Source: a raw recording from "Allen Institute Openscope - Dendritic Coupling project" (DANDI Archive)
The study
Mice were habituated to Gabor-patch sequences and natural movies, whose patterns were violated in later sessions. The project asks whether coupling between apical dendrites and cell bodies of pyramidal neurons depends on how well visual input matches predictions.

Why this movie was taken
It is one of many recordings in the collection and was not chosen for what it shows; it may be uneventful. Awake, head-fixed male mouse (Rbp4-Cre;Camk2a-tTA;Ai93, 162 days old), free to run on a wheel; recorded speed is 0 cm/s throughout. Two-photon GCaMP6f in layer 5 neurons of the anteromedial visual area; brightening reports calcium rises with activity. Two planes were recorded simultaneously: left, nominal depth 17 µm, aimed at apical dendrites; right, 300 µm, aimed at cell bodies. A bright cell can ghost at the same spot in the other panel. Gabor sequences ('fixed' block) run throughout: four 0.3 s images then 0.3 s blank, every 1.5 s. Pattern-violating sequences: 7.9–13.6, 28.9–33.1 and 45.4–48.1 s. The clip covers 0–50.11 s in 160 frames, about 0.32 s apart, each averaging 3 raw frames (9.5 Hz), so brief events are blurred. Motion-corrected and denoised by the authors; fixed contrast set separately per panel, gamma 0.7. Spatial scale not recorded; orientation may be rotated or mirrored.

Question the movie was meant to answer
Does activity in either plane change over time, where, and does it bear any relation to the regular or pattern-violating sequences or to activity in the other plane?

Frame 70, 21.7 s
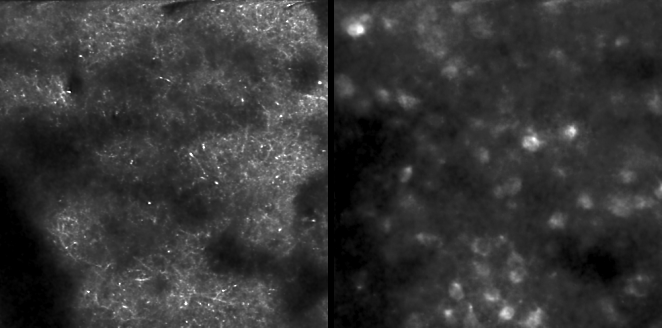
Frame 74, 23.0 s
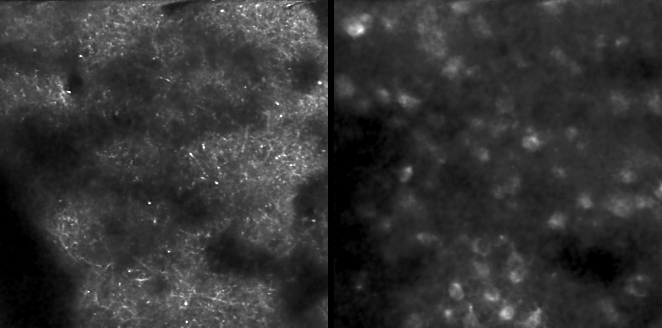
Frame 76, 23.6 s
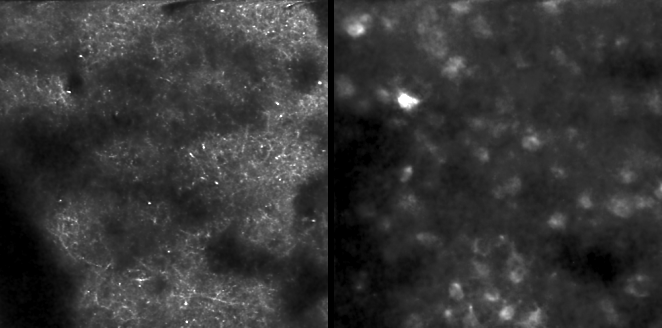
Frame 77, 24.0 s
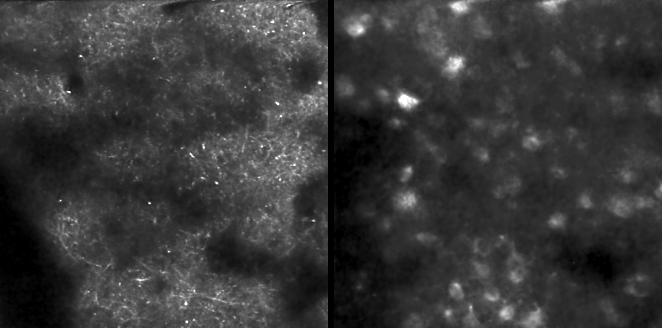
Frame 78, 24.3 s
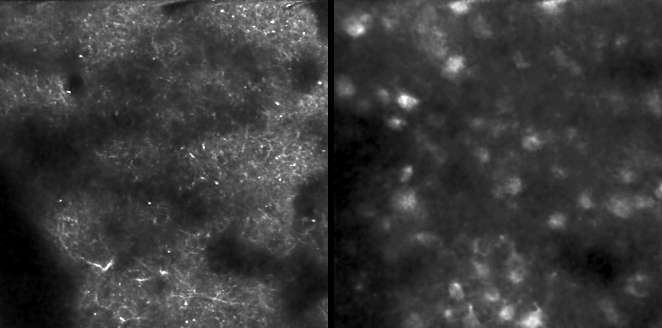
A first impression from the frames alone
One tuft process lights up only with both bursts of one soma. The notes report this process at 21.7-22.1 and 48.5-48.8 s, peaking with the soma each time and falling sooner, with no comparable rise between. The positions differ, so ghosting is unlikely. One pair seen in regular sequences and again just after a violation is the kind of pair needed to ask whether coupling changes. Two coincidences do not prove one neuron, and the pair was selected from many possible matches.

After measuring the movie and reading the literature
One tuft strand brightened with one cell body
In 50 seconds of recording, a short strand of dendrite near the brain surface brightened with both large bursts of one deeper cell body, but over three recordings of the same mouse only 3 of that cell body's 8 detected events had a clear matching rise in the strand, and nothing shows that the two belong to one cell.

What the claim needs first: tracing through a structural stack, which is not available, and trials by sequence type, which this clip does not hold. The test of 'only' could be run and went against it: over three recordings of this mouse, 3 of 8 soma events had a tuft rise above 5 MAD, and 2 of 5 tuft events had no soma event.

What is seen is narrower and real. A short process at the right edge of the tuft plane brightens at frames 70-71 and 155-156 with both large bursts (2 of 2) of a ring-shaped soma in mid-field of the deep plane. Both compartments start and peak in the same 0.32 s frame; the process then falls sooner, also when clipped soma pixels are removed. Neither plane shows a meaningful ghost.

The pairing exceeds chance in this clip. Each of the two is the other's best match over its plane, and no circular shift of 145 gave any of 26 somata as strong an excess, though by a thin margin (3.51 against 3.38). But a second soma, which fired only at the second event and at frame 119, has an even larger excess and points to the same place. The first event lit 40 tuft components and another soma. So the site is linked to activity of this soma, not uniquely.

The two tuft patterns differ in shape and the image texture changed between them without lateral shift, so focus probably moved. Even so, both resemble the event at the matched site six days earlier (ranks 1 and 3 of 152 frames), which suggests a recurring process. In that session it brightened with this soma once, inside a widespread event, and not with two further soma events; one day before the main movie, soma and site each fired once, apart. Site matching and depth are uncertain, so these absences are weak.

Same neuron is about as likely as not. If true, soma events without tuft are ordinary: in traced V1 layer 5 cells about 40% of somatic events fade before the tuft, while only 1.4% of tuft events lack the soma (PMC6974354). Averaging and denoising limit timing; excerpting 480 of 37,456 raw frames can make the pair look exclusive. Both large bursts fell in regular sequences, the second 0.4 s after a violating block, so no effect of violation can be read. The record poses the question and I found no paper reporting these planes. A structural stack, or tuft-to-soma ratios over the full session at matched somatic amplitude, would decide.

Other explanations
1. Tuft of another neuron, sharing input or coincident: about 45%. For: event 1 has 40 lit components; soma (280,184) points to the same site; the frame-59 match six days earlier lies in a widespread event; tuft rises without this soma. Multi-event somata with a mutual match above their own null are common: 9 of 26 here, 4/16, 9/16, 0/45 and 26/54 in the others, some flagged possible ghosts. Against: event 2 has only 7 components and soma (280,184) is silent at event 1. 2. Two different processes at one place: about 7%. For: different shapes, image change. Against: 50 shared pixels; both resemble the earlier-session event. 3. Optical ghost: below 2%. 4. Motion, denoising, display or excerpt artefact: below 3%. 3-frame averaging hides order within 0.32 s and the authors' denoising may smooth kinetics, so neither lead nor exact decay is claimed; neither step would readily create a match at different positions in two planes. The excerpt (480 of 37,456 raw frames) could make a loose pair look exclusive, and the other sessions suggest it did.

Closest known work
Nearest: PMC6974354 (opened, passages), Francioni 2019: traced layer 5 neurons in awake mouse V1. Same: tuft and soma transients coincide, soma slower, about 40% of somatic events fade before the tuft, 1.4% of tuft events lack a somatic event, coupling not altered by visual stimulation. Differs: V1, traced cells, no pattern violation. PMC10860604 (opened, passages): related stimulus, somata and tufts not in the same neurons, calls for simultaneous multiplane imaging. PMC10192216 (opened, passages): its dataset. Beaulieu-Laroche 2019 seen only as cited, not opened. Left as new: only one untraced example in area AM.

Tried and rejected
Ghosting. Clipping as the cause of slower soma decay. Lateral drift. A tuft lead: both start in the same 0.32 s frame. Circular shifts as proof of one neuron: other pairs pass too, and a second soma points to the same site. The earlier-session coincidence as confirmation: many dendrites and somata lit together.

